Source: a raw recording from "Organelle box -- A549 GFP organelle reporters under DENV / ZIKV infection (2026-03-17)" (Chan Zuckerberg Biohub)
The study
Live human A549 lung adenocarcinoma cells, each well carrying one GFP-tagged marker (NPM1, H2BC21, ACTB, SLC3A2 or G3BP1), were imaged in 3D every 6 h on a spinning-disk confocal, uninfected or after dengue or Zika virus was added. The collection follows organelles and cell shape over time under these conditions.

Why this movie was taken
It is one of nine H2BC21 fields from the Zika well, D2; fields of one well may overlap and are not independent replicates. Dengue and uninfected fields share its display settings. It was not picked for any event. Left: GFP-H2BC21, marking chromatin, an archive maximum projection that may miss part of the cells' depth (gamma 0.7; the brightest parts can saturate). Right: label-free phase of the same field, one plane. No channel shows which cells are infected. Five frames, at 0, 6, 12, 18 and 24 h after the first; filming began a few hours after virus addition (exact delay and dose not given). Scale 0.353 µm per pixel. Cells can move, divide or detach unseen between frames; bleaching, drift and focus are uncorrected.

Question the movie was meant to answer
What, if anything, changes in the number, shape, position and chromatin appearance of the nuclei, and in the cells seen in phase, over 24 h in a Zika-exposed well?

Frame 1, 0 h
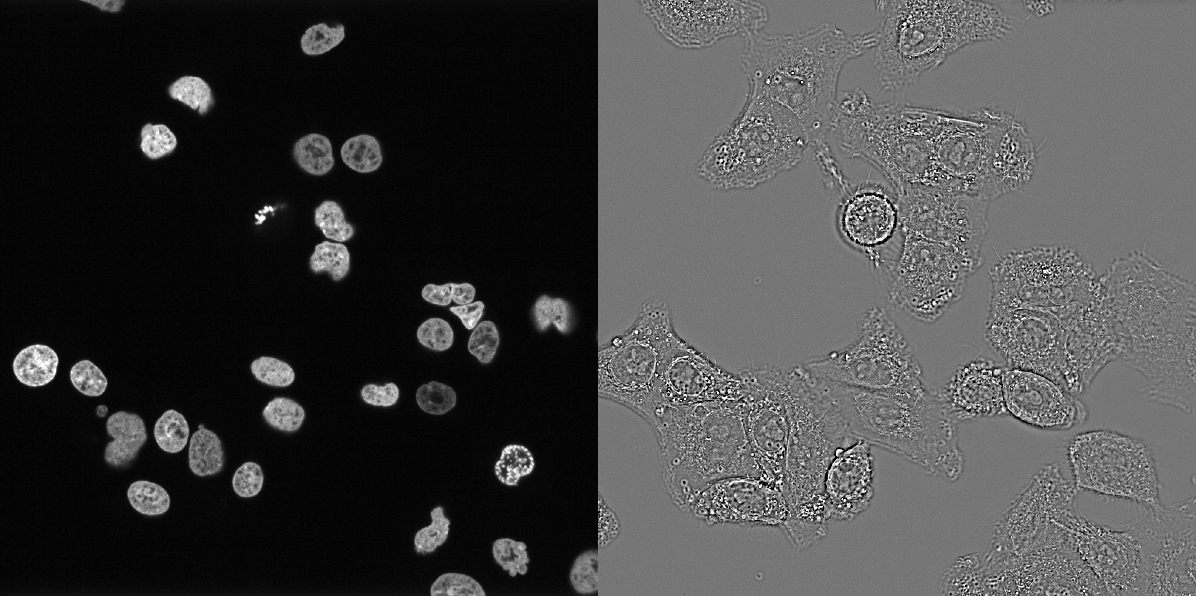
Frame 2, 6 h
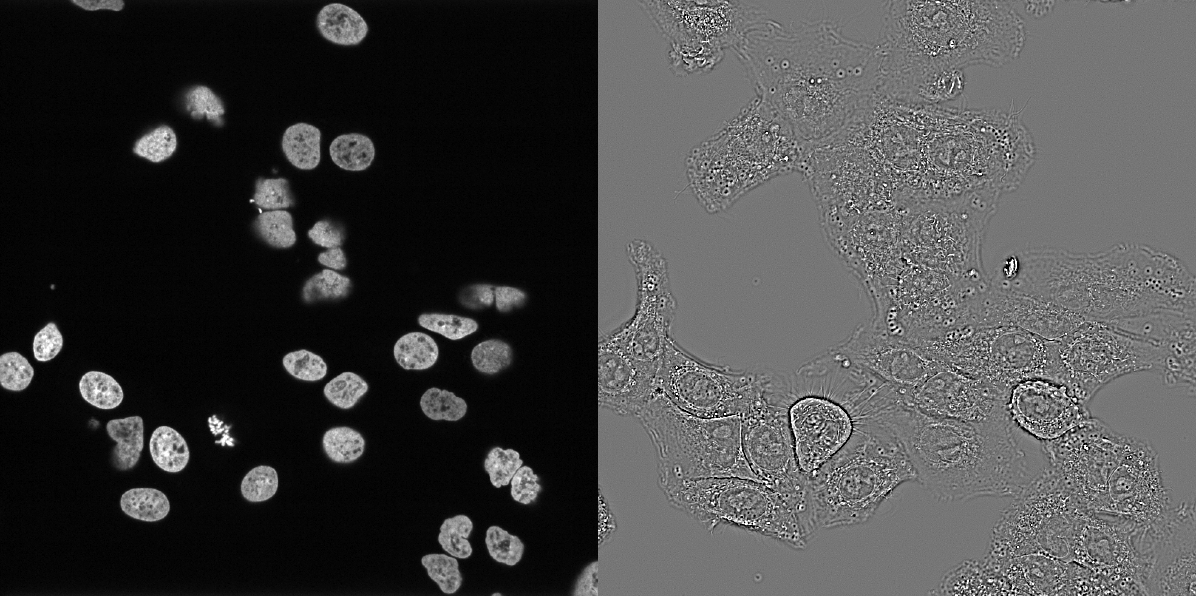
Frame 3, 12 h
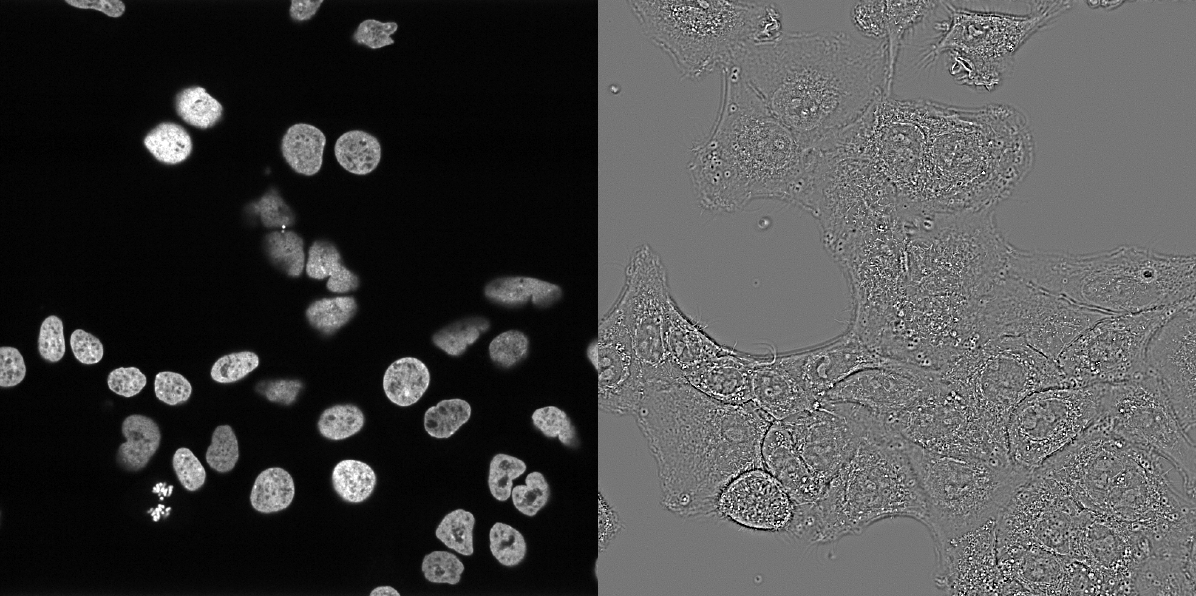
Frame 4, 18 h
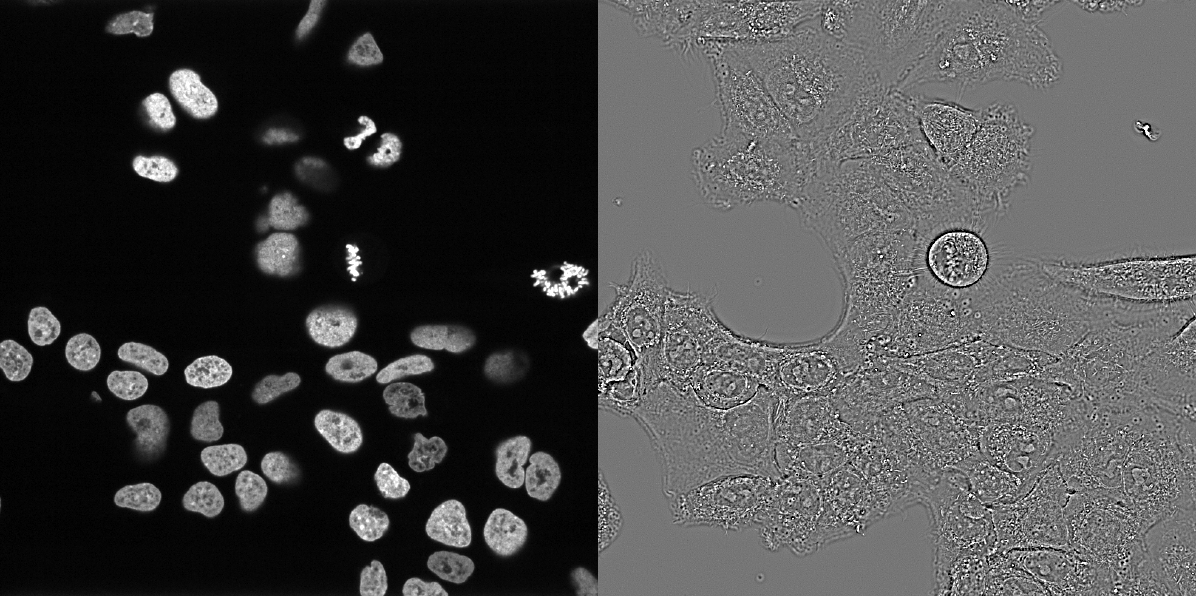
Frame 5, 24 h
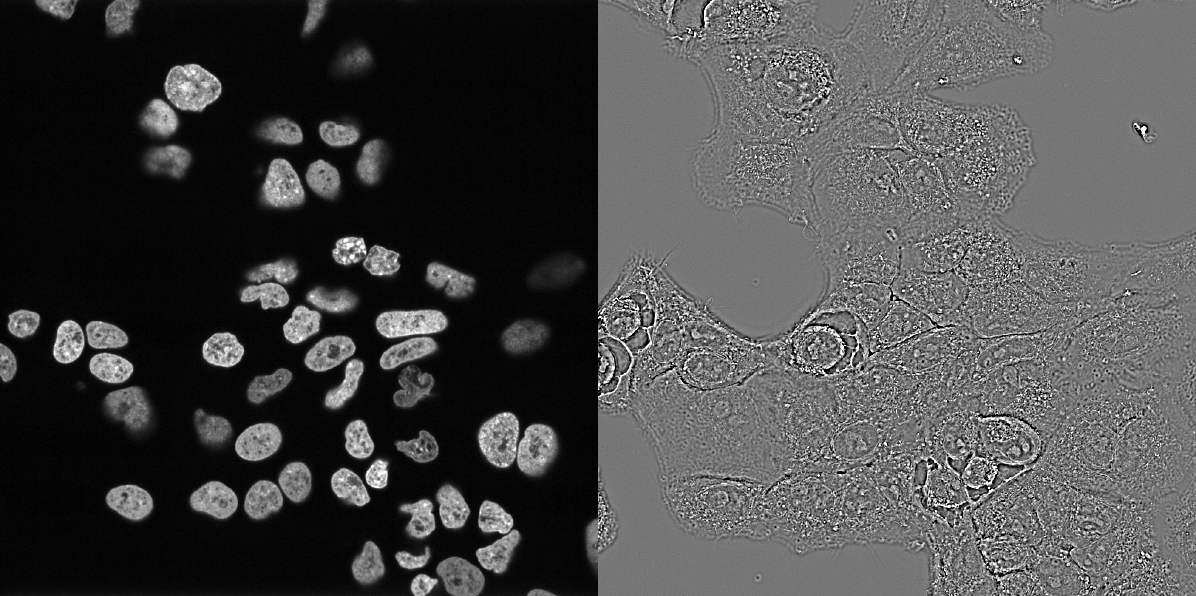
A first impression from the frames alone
Compact cells beside clear crescent spaces go from one site to several within 6 h. Seen: sharp-edged clear crescents appear around compact cells at the left border at 18 h and at several separate sites by 24 h, where the cells had been flat or not compact. Their nuclei are not fragmented. Known: Zika can cause extensive ER-derived vacuolation with paraptosis-like death in some cells, while entosis and pre-mitotic rounding under neighbours can also leave clear spaces. Inference: a late-onset change is spreading or becoming more frequent, but one plane cannot separate a vacuole inside a cell from a gap between cells.

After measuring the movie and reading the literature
Clear pockets beside compacted cells, one Zika well
At 24 h of filming, clear sharply bounded pockets beside compact cells were seen at five sites in two of three fields of one Zika-exposed well and in none of three dengue or uninfected fields, too few to show that Zika causes them, and the images cannot tell vacuoles inside a cell from gaps between cells.

What is missing comes first. No membrane, ER or infection marker, phase z-stack or second Zika well is available here, so what the pockets are and whether Zika causes them are untested. The comparison is by unblinded eye.

In the main movie, clear sharp-edged pockets beside compact cells are absent at 0, 6 and 12 h, present at one site at 18 h and at three at 24 h, in about four to six cells beside 46 segmented nuclei. The reader's fourth site, at the top border, looks like a broad opening beside a retracted cell and is not accepted. "Spreading" rests on two time points. The clearest case, at the concave edge, is a flat cell at 12 and 18 h and a round body half-ringed by septate chambers at 24 h. Its nucleus stays interphase: 149, 162, 150 µm². Other nuclei are less tidy: one at the left border may shrink from 131 to 95 µm², one at lower centre is small and bright, and those in ZIKV_3 are indented or lobed.

Two clear or fairly clear sites recur in ZIKV_3 at 24 h; ZIKV_7 is weak. None was seen in one dengue and two uninfected fields, and enlarging the most suspicious control sites showed only rounded cells and slit gaps. Two of three Zika fields against none of three others gives p = 0.2; without the main movie, p = 0.4. Wells are one against two. I put a Zika effect at about 50%.

Measurements did not help the claim. Two detectors missed known pockets. A general edge index rose in the main movie but not in ZIKV_3, and was as high in some uninfected frames. Pockets were not smoother than thin cytoplasm.

Zika vacuolation of other cell types fits the single-nucleus septate unit (about 40%). Gaps left by contracting cells fit the lower-centre group (about 38%); rounding of Zika-infected A549 is reported. Entosis is possible (about 15%), but the crescent host nucleus described for it is not seen at the concave edge.

The data handling matters. The pockets are in a single phase plane, not in the GFP projection, so the projection did not make them; but one plane cannot tell vacuole from gap, phase reconstruction sharpens edges, and a host nucleus outside the GFP projection could be missed. Frames 6 h apart hide order and fate.

The record has no such result and no paper. The original vacuolation paper was not accessible; the nearest opened is the review PMC6971992. This is best filed as a modest, possible new instance of a known kind.

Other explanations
1) Gaps between cells, left by a cell contracting among or under neighbours, with retraction fibres as septa. For: lower-centre spaces lie between separate cells; sharp body edge; crowding rises 27 to 46 nuclei. Against: DENV_1, with 57 nuclei, shows none, one field only. About 38%; could itself be infection-driven, as rounding of Zika-infected A549 is reported.
2) Entosis. For: round body in a clear space, neighbours that could be hosts at the left border and in ZIKV_3. Against: no crescent host nucleus at the concave site, though an out-of-projection nucleus is not excluded; that sign is described as characteristic. About 15%.
3) Mitotic rounding. Against: nuclei at the sites are interphase, and metaphase cells round up without pockets. Pre-mitotic or just-divided cells not fully excluded, for example the small bright lower-centre nucleus. About 4%.
4) Artefact of focus or phase reconstruction. Against: nuclei register with the compact bodies, neighbours are in focus, second field agrees. About 3%.

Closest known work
Nearest opened: PMC6971992 (passages), a review reporting, from time-lapse and EM work, extensive ER-derived vacuoles then paraptosis-like death in Zika-infected cells; same virus, similar appearance; no A549 phase data in passages read.
PMC7508361 (opened, passages): Zika-infected human myoblasts, vacuolization by EM at 48 h; other cell type, later time.
PMC9555206 (opened, passages): Zika-infected neural progenitors, 217 of 247 (88%) infected cells vacuole-positive; other cell type; EM shown for some experiments.
PMC9431523 (opened, passages): Zika in A549, impedance falls with rounding from about 24 h post infection; same cell line and near timing, no pockets in passages read.
PMC10907354 (opened, passages): entosis review, inner cell in a large vacuole and crescent host nucleus; no virus.
PMC5470047 (Monel 2017): tried, not in the open collection; its content is known here only through checks, which name HeLa, fibroblasts and astrocytes.
PMC5505699: not opened, abstract only, mitosis-driven entosis.
Left as possibly new: live label-free view in A549 of pockets appearing within 6 h beside an intact tagged nucleus. Absence from print was not shown; searches were few and abstract-level.

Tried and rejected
Two automatic pocket detectors failed the positive control: a check gave no strong candidates anywhere, and a check missed all but roughly one known pocket; its loose-threshold hits included uninfected, dengue and early Zika frames. Their counts are evidence for neither side. The thick-edge index rose in the main movie (5.2, 12.0, 16.6 per mille at 12, 18, 24 h) but ZIKV_3 fell from 9.6 to 8.1 between 18 and 24 h, ZIKV_7 was 12-17 throughout, DENV_1 reached 15.2 and uninfected frames 18.2 and 19.5 (the latter partly defocused with a border band); not specific, and it does not support a Zika effect. Cross-correlation drift after 6 h gave implausible shifts of hundreds of pixels and was discarded; the sheet outline stays in place by eye. A whole-frame recheck of control frames at higher zoom failed with a script error; only selected sites were enlarged.

